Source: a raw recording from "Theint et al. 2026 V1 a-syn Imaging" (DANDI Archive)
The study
Lewy body dementias involve alpha-synuclein aggregates in cortical neurons and impaired visual perception. The authors injected primary visual cortex (V1) of Thy1-jRGECO1a mice with alpha-synuclein pre-formed fibrils, which seed aggregates, or a control solution, then imaged the awake mice through a cranial window over the following months.

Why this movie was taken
It is one of many sessions comparing spontaneous and visually evoked activity. Mouse 308, head-fixed, 3 months after injection; the file does not say which injection. Two-photon imaging of upper-layer V1. jRGECO1a brightens when neurons and their processes fire; it does not report aggregates. Left: fluorescence, fixed contrast. Right: the same field as dF/F against each pixel's 30th percentile in the clip, 0% (black) to +66% (white); faint flickering grain is photon noise. By protocol, gratings drifting in one of 8 directions were shown to the opposite eye for 1 s, then 3 s gray screen; onset times and directions are not in the file. The clip is a 60 s excerpt, 150 frames 0.4 s apart, each averaging 4 raw frames (10 Hz), so fast events are blurred. Frames were aligned in-plane; motion in depth remains and bleaching is uncorrected. Pixels are 1.1 µm. Nobody selected it for content.

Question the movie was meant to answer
What activity do V1 neurons show during grating viewing, and does alpha-synuclein pathology affect it?

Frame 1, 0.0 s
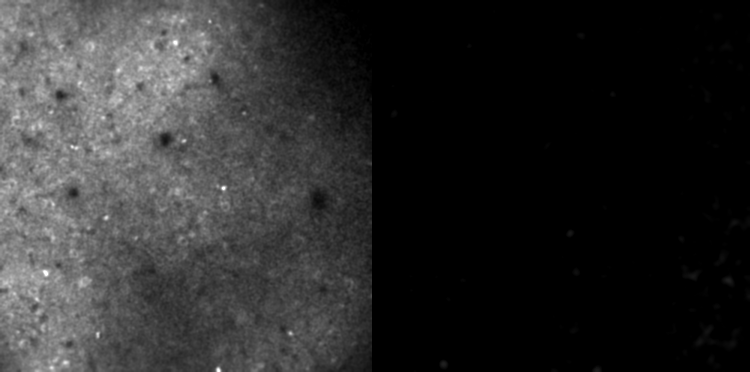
The system is a sheet of upper-layer primary visual cortex in an awake mouse, where excitatory neurons are embedded in a dense felt of dendrites and axons, the neuropil. When a neuron spikes, voltage-gated channels admit calcium, which binds jRGECO1a and brightens it; pumps and buffers then clear the calcium. In anesthetized Thy1-jRGECO1a mice the signal halves within 0.11-0.18 s of a response [PMC6181368], so a burst should fade largely within one or two of these 0.4 s frames, and longer signals imply continued spiking. In healthy mouse V1, drifting gratings drive sparse subsets of neurons tuned to direction or orientation, while running and arousal change activity across the whole population. The experiment asks whether seeded alpha-synuclein aggregates alter this balance; this mouse's injection is unknown, and aggregates are invisible here.

At this moment the local network is quiet. The neuropil lies slightly below its reference level, with no clearly active cell body. Round dark gaps are probably vessels seen end-on, with some unlabelled cells or nuclei. The small, very bright puncta show no matching dF/F, so they are probably stable deposits rather than firing neurons; jRGECO1a is known to accumulate in lysosomes [PMC4846379], and lipofuscin is an alternative.

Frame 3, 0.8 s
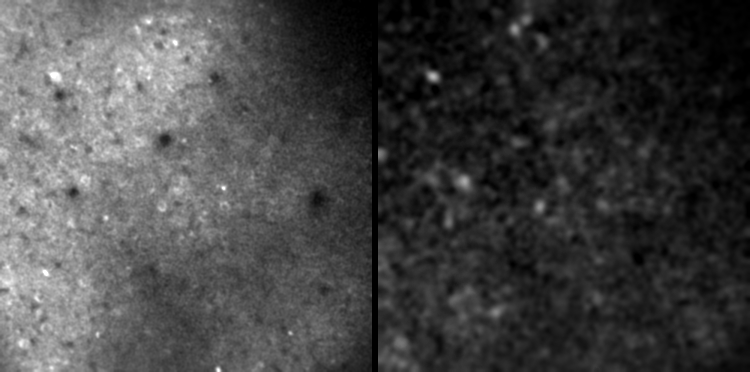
The network appears to shift abruptly from quiet to more active, but the tissue probably moved in depth at the same time. After only faint flicker at 0.4 s, dF/F rises modestly across much of the neuropil by 0.8 s, with a few compact, soma-sized spots standing out. One beside a vessel is now plainly bright in raw fluorescence, and several ring-shaped cell bodies, their dark centres probably indicator-poor nuclei, are clearer. If real, this combines calcium entry in a sparse set of firing neurons with weaker, shared activity in dendrites and axons, as a grating or an arousal change could evoke.

However, several of the supposedly stable puncta dim or vanish together, which calcium clearance would not readily explain; the plane probably shifted, bringing other cells into focus. A mouse starting to move could cause both the shift and real activation, and without stimulus or running records these cannot be separated.

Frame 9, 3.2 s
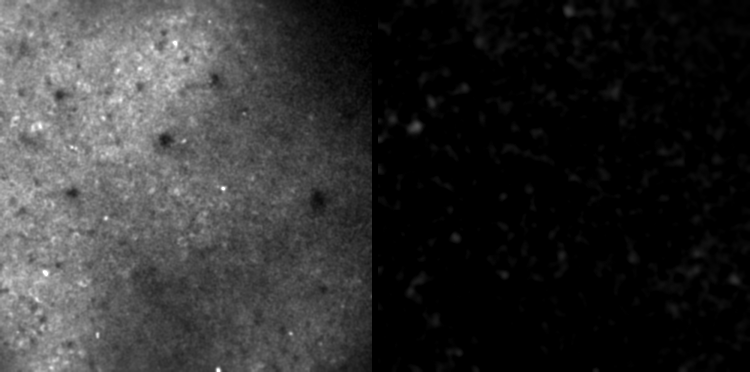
The network stays active for about two seconds as different neurons take turns, then falls quiet almost everywhere. The cell beside the vessel is still bright at 1.2 s but has faded by 1.6 s; a few cells to its side of the field peak between 1.2 and 2.0 s, and another holds its signal from 2.4 to 2.8 s before fading. Each rise lasts roughly one to three frames, which fits brief spike bursts followed by calcium clearance and indicator unbinding. Most vessel gaps and bright puncta stay put meanwhile, so this turnover of cells looks more like firing than a changing focal plane, although small depth shifts remain possible.

The neuropil fluctuates, with a brief regional rise at 2.0 s, then drops to baseline or below by 3.2 s; only one compact spot, already active at 2.8 s, clearly remains. Shared input to dendrites and axons has probably waned, but so uniform a drop could partly be optical. A grating response cannot be distinguished from spontaneous activity.

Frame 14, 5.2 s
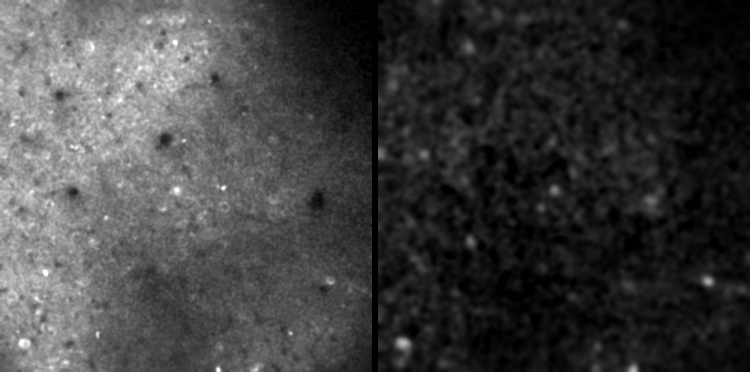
The network leaves its lull, and sparse neurons again fire in turn rather than as one synchronized volley. At 3.6 s dF/F rises through the neuropil on one side of the field, and two soma-sized spots there light up and then fade by 4.0 s. Another cell nearby peaks at 4.4 s, and a different one flares at 4.8 s and is nearly gone by 5.2 s, as expected when a short spike burst ends and calcium is cleared. By contrast, a ring-shaped cell near the field's edge builds to a peak over 4.4–4.8 s and is still raised at 5.2 s, suggesting repeated or prolonged firing.

Because vessel gaps and most puncta stay in place, these transients are probably spiking. The neuropil signal spreads but remains weak, consistent with modest shared input; its rebound within one frame of the lull could still be partly optical. The peaks span about 1.6 s, so neither a grating response with cells of different latencies nor spontaneous firing is excluded.

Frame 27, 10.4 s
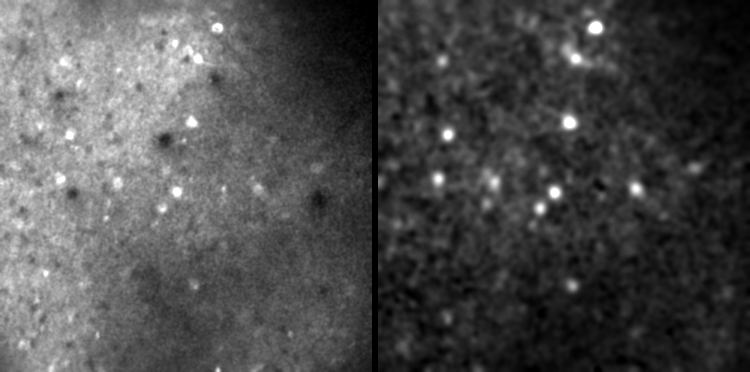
Upper-layer V1 moves from scattered firing to a near-synchronous event. A broad rise at 5.6 s lifts neuropil by about 12% with two bright somata between the large vessels, then ebbs through 6.4-7.2 s while small groups of cells flicker. At 8.4 s a pear-shaped neuron above a central vessel flares beyond the dF/F ceiling; by 9.2 s it is near baseline, at 9.6 s it rises again, and from 10.0 s it is back at the ceiling, so it fires two separate bouts. At 10.0 s several other somata join, and by 10.4 s about fourteen widely separated neurons are active over neuropil raised by 14%. A thin process beside one bright soma also lights up, probably a dendrite sharing its calcium rise.

Shared drive, such as a grating or an arousal surge, would explain this sparse recruitment. Yet the stable puncta lose about a fifth of their contrast at 8.0-8.4 s, recover, and dim again at 10.0-10.4 s, so the plane probably shifted in depth and the number of recruited neurons is uncertain.

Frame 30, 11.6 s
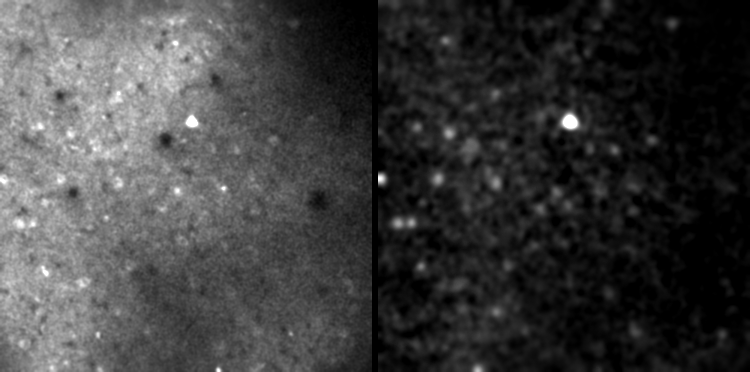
The shared event lasts about a second before it breaks up, with one neuron firing strongly throughout. At 10.8 s many of the cells recruited at 10.4 s have dimmed but others replace them, so about as many are active, and the neuropil stays roughly 14% above its reference level. At 11.2 s it is still 15% up, and one soma brightens within a patch of raised, streaky neuropil, perhaps its own and neighbouring dendrites, before both signals fall by 11.6 s, when the neuropil is only 6% up. Calcium clearance as input wanes would produce this fall.

The pear-shaped cell above the central vessel instead stays intense. Its second bout, begun at 9.6 s, has outlasted a single transient many times over, so it is probably firing repeatedly; its duration also exceeds a 1 s grating, but that alone does not indicate pathology. The fluorescence is at the display ceiling, so its true amplitude is unknown.

The cell count needs caution: stable puncta remain 10-20% dimmer than usual and several somata dip together at 10.8 s and return at 11.2 s, suggesting the plane is still displaced and rocking in depth.

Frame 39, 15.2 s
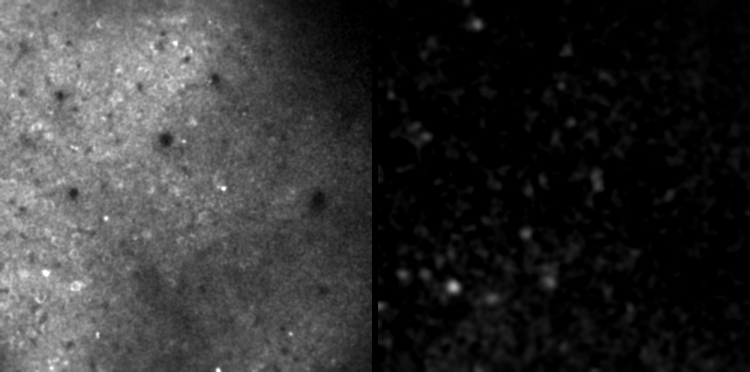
Activity stays high for about three seconds as different neurons take over, then stops abruptly. At 12.0 s about fifteen somata are active and the neuropil is 11% above its reference level, consistent with renewed shared input. Eight to thirteen cells remain active in each frame from 12.4 to 14.4 s, including one near the central vessel at 13.6-14.0 s, as firing passes around the field. At 14.8 s the neuropil is still raised and two somata flare strongly, one ring-shaped and in a previously quieter area; by 15.2 s only that cell and a few others signal and the neuropil is back at its reference level.

The pear-shaped neuron ends its long bout: at the ceiling through 12.4 s, it is weaker but clearly active until 13.2 s, then fades by 13.6 s, with only a weak rise at 14.4-14.8 s. The bout, begun at 9.6 s, lasted nearly 4 s, so it was probably sustained by repeated spiking. Puncta stay dim until 13.2 s and recover by 13.6 s, as the plane returns, so depth movement may have shaped this cell's apparent duration; it does not explain the quiet at 15.2 s, when puncta are at full contrast.

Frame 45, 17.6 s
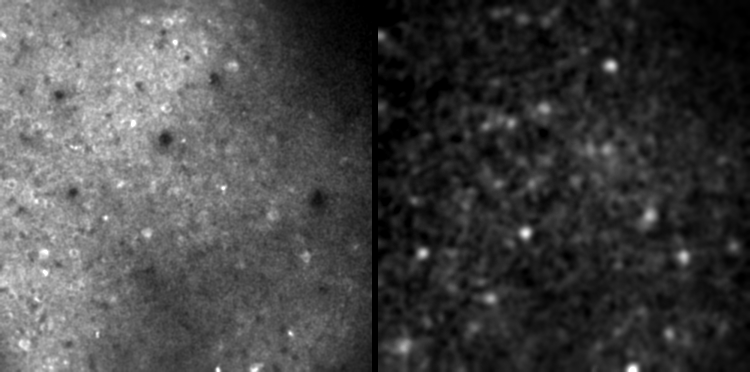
The network recovers from its lull and fires two brief volleys by largely different neurons. A few cells on the more strongly fluorescent side rise by 15.6 s, joined by others and the local neuropil at 16.0 s. Most fade over the next 0.4-0.8 s as calcium clears, while one soma near the field's edge peaks later, at 16.4 s. At 17.6 s several cells on the previously quiet, dimmer side brighten, after neuropil between the two large vessels begins rising at 17.2 s, probably reflecting a shift in local synaptic input.

One neuron below the central vessel takes part in both volleys with a quiet gap between. A ring-shaped neuron above that vessel peaks at 17.2 s and is fading by 17.6 s; it lies about 30 µm from the pear-shaped cell, which stays quiet. Grating onsets 4 s apart cannot explain both volleys; onset and offset responses or spontaneous firing could. Puncta hold their full contrast throughout, so these volleys and the neuropil recovery probably reflect real firing rather than motion.

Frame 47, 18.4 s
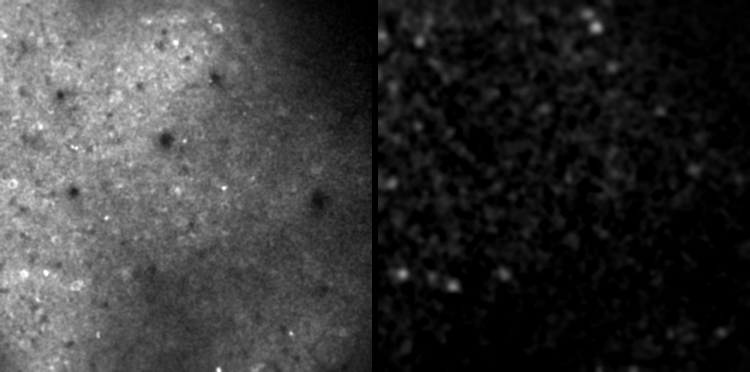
The second volley ends and the network drops back to quiet, as spiking stops and calcium is cleared from the recruited cells. The two neurons near the outer large vessel and the one below the central vessel fade in steps, each still visible but weaker at 18.0 s and lost by 18.4 s, the course expected if spiking ends around 17.6 s. The neuropil falls from 12% above its reference level to 2%, suggesting that its shared input has waned.

A few other cells take over briefly. One in the dimmer area peaks at 18.0 s and is gone by the next frame, which is not too fast for this indicator, while a ring-shaped soma on the bright side is raised in both later frames. At 18.4 s a neighbour of that soma and a pair at the far edge brighten.

Puncta and vessel gaps hold steady in contrast, so this lull and handover are probably neural rather than a change of focal plane.

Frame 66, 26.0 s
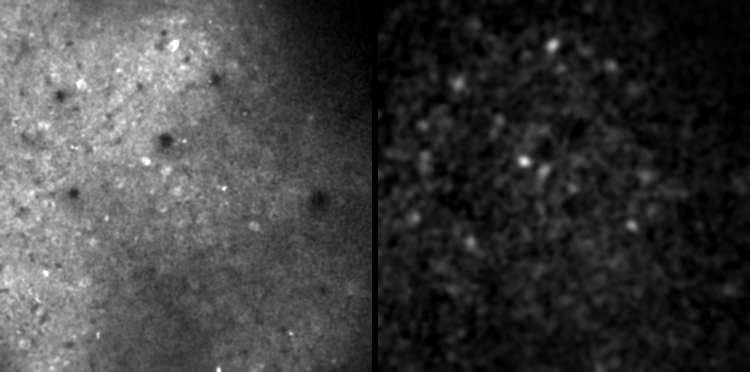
Upper-layer V1 passes through two lulls, each followed by a few successively active neurons, and then reaches a modest event. At 19.6 s dF/F is near or below baseline almost everywhere, and it is again at 23.2 s, when the neuropil is about 5% below its reference level. Puncta keep full contrast in both lulls, so shared input has probably waned.

Between them, at 20.4 s the neuropil rises by 8% and several somata on the brighter side are active; at 22.0 s one soma at the field's edge becomes intense over diffuse neuropil. One near the field's corner, raised at 20.8-21.2 s, rises again at 24.4-24.8 s but not at 22.4 or 23.6 s, so it probably fired two bursts. Their spacing is near the 4 s grating cycle, but two events cannot establish locking.

Beside the central vessel, a neuron that rose at 22.0 s flares strongly at 24.4-24.8 s, dips, and brightens again at 26.0 s, through repeated spiking. Others have then joined it, including ring-shaped somata far apart, while neuropil rises about 7% on both sides, suggesting renewed shared drive from a grating or arousal.

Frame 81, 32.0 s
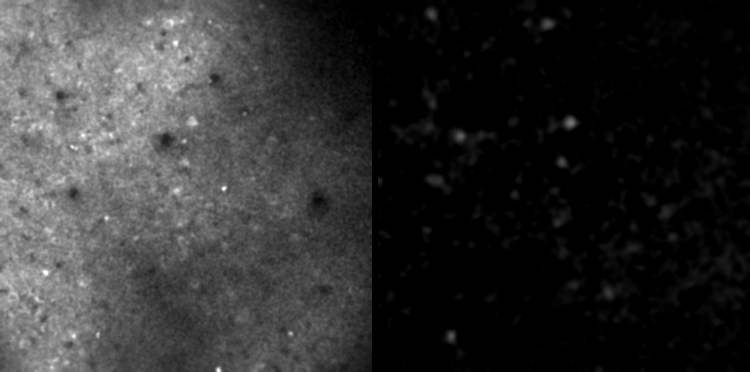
Upper-layer V1 swings between quiet and a population event, then returns to scattered firing. By 27.2 s the cell beside the central vessel and its companions have gone dark as spiking stops and calcium is cleared, but a faint spot already marks an adjacent pair of somata below that vessel. The pair is bright at 27.6-28.0 s, alongside scattered cells and neuropil raised by about 10%, and faint by 28.8 s, a rise and fall that suits a spike burst. The neuropil rise suggests broad synaptic drive, such as a grating or arousal.

As the event ends, the pear-shaped neuron above the central vessel flares nearly to the dF/F ceiling at 28.4 s and weakens at 28.8 s. It is active again at 32.0 s but not at 30.0 or 31.2 s, so it fires separate bursts, here without its earlier prolonged activity. After near-silence at 29.6-30.0 s, one soma flares at 30.4 s and another, beside a small vessel, is active from 30.8 to 31.6 s with only modest neuropil.

Vessels and puncta keep their contrast through the field-wide falls, so waning input is the likelier cause.

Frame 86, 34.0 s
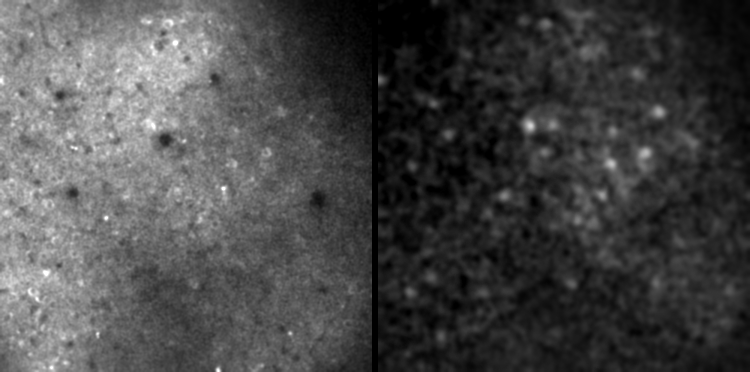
Upper-layer V1 falls into a lull deeper than the one at 19.6 s, then rebounds into a broad event carried by other neurons. The pear-shaped soma above the central vessel is still weakly active at 32.4 s but has almost gone by 32.8 s, as expected when spiking stops and calcium is cleared. By 33.2 s dF/F is at or below baseline nearly everywhere and the neuropil lies about 8% below its reference level.

Recovery begins at 33.6 s in the dimmer half, where neuropil and a few somata rise while the far side is still depressed. By 34.0 s neuropil is raised across the field, by roughly 20% in the dimmer half but only 5-10% in the brighter half, and about seven somata stand out, mostly between the two large vessels, including one on the central vessel's opposite flank. This staggered onset probably reflects spatially uneven synaptic drive, from a grating or arousal. Puncta keep near-full contrast on both sides during the lull and rebound, so loss of focus or tilt is an unlikely main cause.

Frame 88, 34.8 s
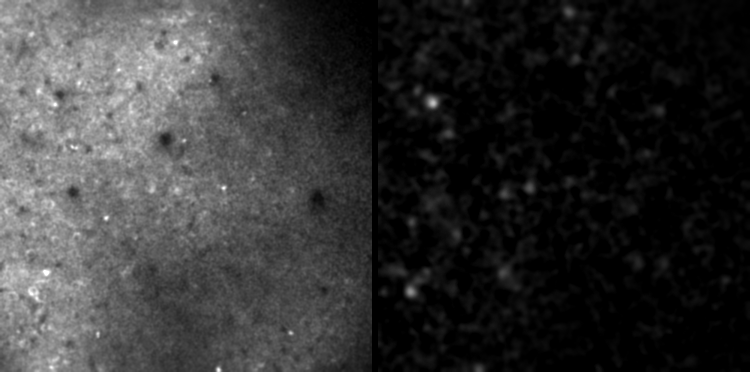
The broad event ends within 0.8 s, and upper-layer V1 returns to quiet with activity passing to a few neurons on the opposite, more strongly fluorescent side. Of the somata recruited between the two large vessels, two are still active but weaker at 34.4 s and nearly gone by 34.8 s, a stepwise decline that suits calcium clearance after spiking stops. The neuropil drops first in the dimmer half, where recovery also began, then almost everywhere, probably as shared synaptic drive wanes.

Two other somata brighten at 34.4 s. One fades, while its neighbour beside a small vessel holds its signal at 34.8 s, as continued spiking would produce. This neighbour also fired at 30.8-31.6 s, roughly a grating cycle earlier. A cell near the cluster of bright rings, faint earlier, also rises.

Puncta keep their contrast on both sides of the field, so the plane did not obviously shift or tilt, and the handover between sides is probably neural.

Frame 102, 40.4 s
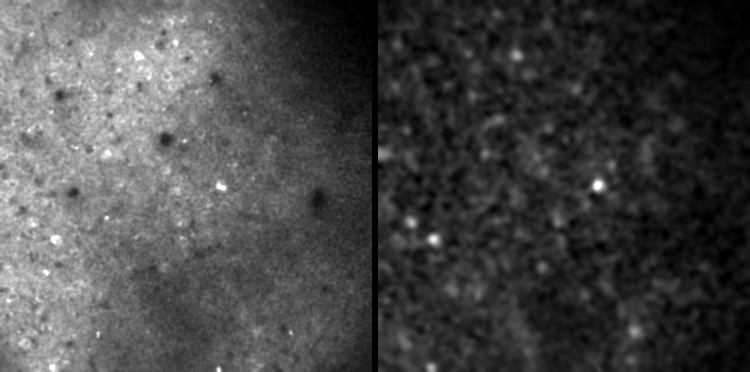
Upper-layer V1 stays mostly quiet for about five seconds, interrupted by a small volley, then enters a broad event by 40.4 s. At 35.6 s one ring-shaped soma dominates. By 36.8 s it has gone, and a neuron just below the central vessel is active with two edge cells and a few weaker ones, over slightly raised neuropil. Most have faded by 37.6 s, the edge cells only dimly visible, as expected when spiking stops and calcium is cleared; by 38.4 s dF/F is near or below baseline throughout.

At 40.4 s neuropil rises field-wide, by about 11%, and several separated somata flare. The strongest, lying against a long-lived punctum between the two large vessels, was already rising at 40.0 s, so its firing led the event. This pattern fits sparse firing within shared drive, from a grating or arousal. The bottom-edge cell fires at both 36.8 and 40.4 s, roughly a grating cycle apart, but most recruits differ, so locking is unproven. Vessels and puncta keep their full contrast as the neuropil rises, which favours real activity over refocusing.

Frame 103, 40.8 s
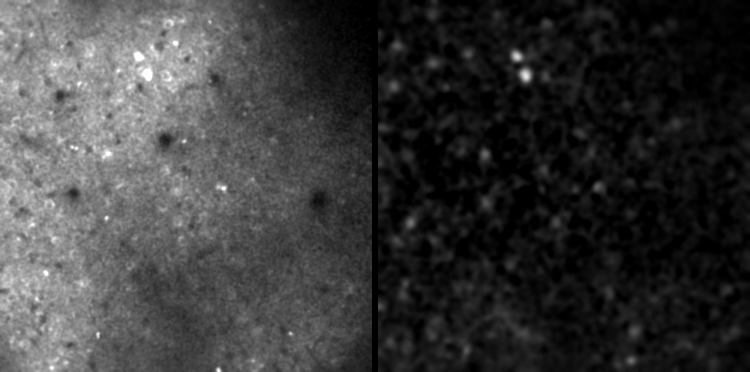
The broad event subsides within one frame, and strong activity passes to two neighbouring neurons on the brighter side, beyond the central vessel. One was already moderately active at 40.4 s and stays so at 40.8 s over a falling background, so it probably kept firing. Its neighbour goes from a weak signal to intense, as a fresh spike burst would produce. The two cells may share input or tuning, but one coincidence cannot show that.

Elsewhere, neuropil falls from about 11% to 4% above its reference level. The strongest soma between the large vessels drops to about a third of its peak, and the punctum it lies against stands out alone again. An intense soma nearer the brighter edge falls from 56% to 21% dF/F. Losses of this size in 0.4 s are expected: in anesthetized mice of this type the indicator's signal halves in 0.11-0.18 s [PMC6181368]. Puncta keep their contrast, so spiking stopping and calcium being cleared explain the change, and the 40.4 s rise can still be read as mainly neural.

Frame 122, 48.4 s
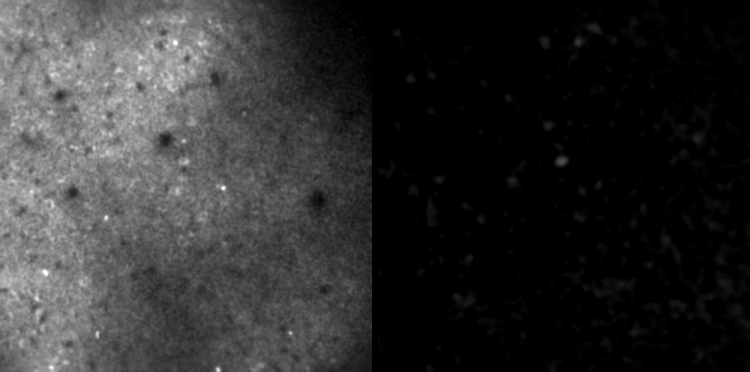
Upper-layer V1 passes activity among small, changing sets of neurons for about five seconds, then falls nearly silent. The active pair has gone by 42.0 s, when a neuron between the two large vessels flares over weakly raised neuropil. By 43.2 s it has faded and a soma below the central vessel is active with a few distant cells. A brief deep lull follows at 44.4 s, with neuropil about 10% below its reference level. From 44.8 s the triangular soma above the central vessel, the pear-shaped cell seen earlier and probably pyramidal, fires again, peaking at 45.2 s, with a neighbour beside that vessel. At 45.6-46.0 s one neuron on the brighter side reaches the dF/F ceiling, joined by weaker companions. This turnover fits brief spike bursts with little shared drive.

By 47.2 s somata and neuropil are low, apart from a single ring-shaped soma at 47.6 s, and at 48.0 s the neuropil is 13% down, probably as input wanes. The pear-shaped cell's neighbour is weakly raised again at 48.4 s, 3.6 s after its first rise, close to a grating cycle but not proof of locking. Puncta keep full contrast in both lulls, so defocus is unlikely; bleaching deepens them slightly.

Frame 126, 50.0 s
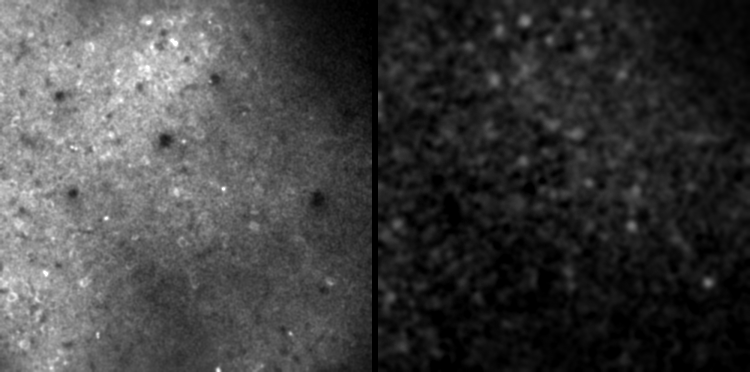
Upper-layer V1 breaks its silence with one strongly firing neuron, then a brief, sparse volley. By 48.8 s a soma below the central vessel passes the dF/F ceiling while the neuropil barely rises above its reference level, so this cell probably fired a burst without strong drive to the surrounding network. It is still intense at 49.2 s, when a ring-shaped soma on the brighter side, a cell near the far corner and a small group at the edge join in. Holding its signal over two frames implies continued spiking; it then fades stepwise, weak at 49.6 s and with little dF/F at 50.0 s, as expected when spiking stops and calcium is cleared.

The neuropil falls nearly everywhere at 49.6 s, then rises diffusely by 50.0 s, to about 7% above its reference level, with only modest somatic signals. Puncta and the resting image stay steady across this swing, so shared synaptic input is a likelier cause than a return to a different depth. Input to dendrites and axons can evidently rise here without making many of these somata fire strongly.

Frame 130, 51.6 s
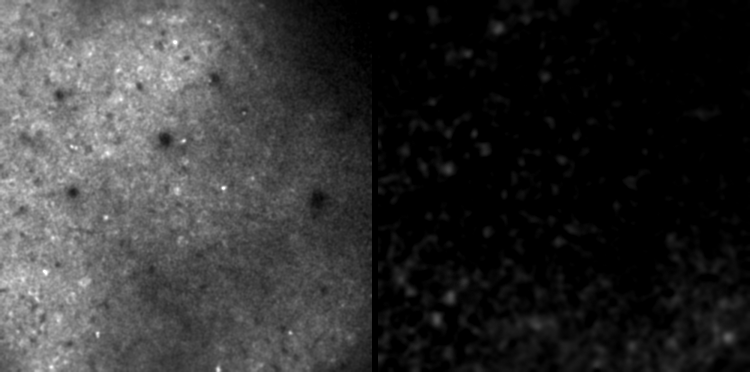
Upper-layer V1 fires another small volley led by one neuron, then falls abruptly to quiet. At 50.4 s the neuropil sinks and only a few scattered cells remain raised. By 50.8 s a compact soma on the brighter side, against a small vessel, becomes intense and stays so at 51.2 s, probably through a spike burst. This cell also fired at 30.8, 34.4 and 42.8 s, so its onsets fall close to multiples of 4 s, which favours grating-driven responses. A ring-shaped cell between the central and outer vessels is moderately active, and neuropil rises diffusely at 51.2 s, consistent with sparse firing within modest shared input.

By 51.6 s the lead soma has dropped from 63% to 13% dF/F, as fast clearance in these mice allows [PMC6181368], so its firing probably stopped around 51.2 s. Neuropil returns to about its reference level across most of the field yet stays slightly raised along the lower edge. Puncta keep their contrast at the top and the bottom, so this unevenness more likely reflects regional differences in waning input than a tilt, though a small optical part is possible.

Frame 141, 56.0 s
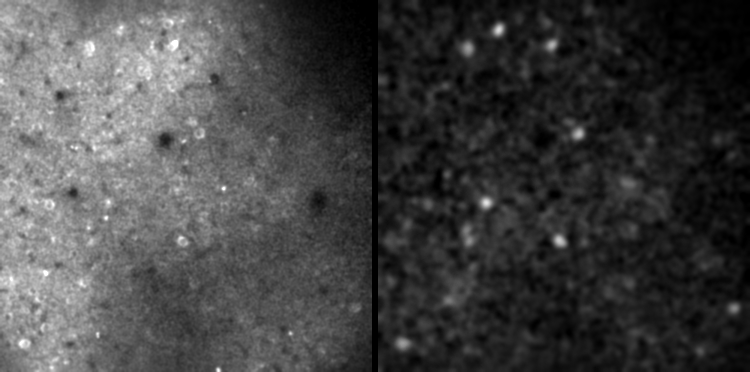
Upper-layer V1 stays largely quiet for about four seconds, with only weak and brief firing, then enters a broad but sparse event by 56.0 s. At 52.4 s only a soma just above the central vessel and a far corner patch are weakly raised. A neuron near the edge of the brighter side is faintly raised at 53.2 s, during a diffuse neuropil rise, flares at 53.6 s as the neuropil falls, is still active at 54.0 s and is gone by 54.4 s, which fits a short run of spikes followed by calcium clearance.

Several scattered somata light up at 55.6 s while the neuropil is only 2% above its reference level. By 56.0 s about eight widely separated somata are active, including one beside the central vessel and one below it, over field-wide neuropil raised by 10%. These first somata thus lead or accompany the neuropil rise. Shared drive from a grating or arousal could recruit such a scattered set. Puncta keep their contrast as the neuropil rises, so refocusing probably contributes little; the rings that stand out are mostly cells whose own signal has risen.

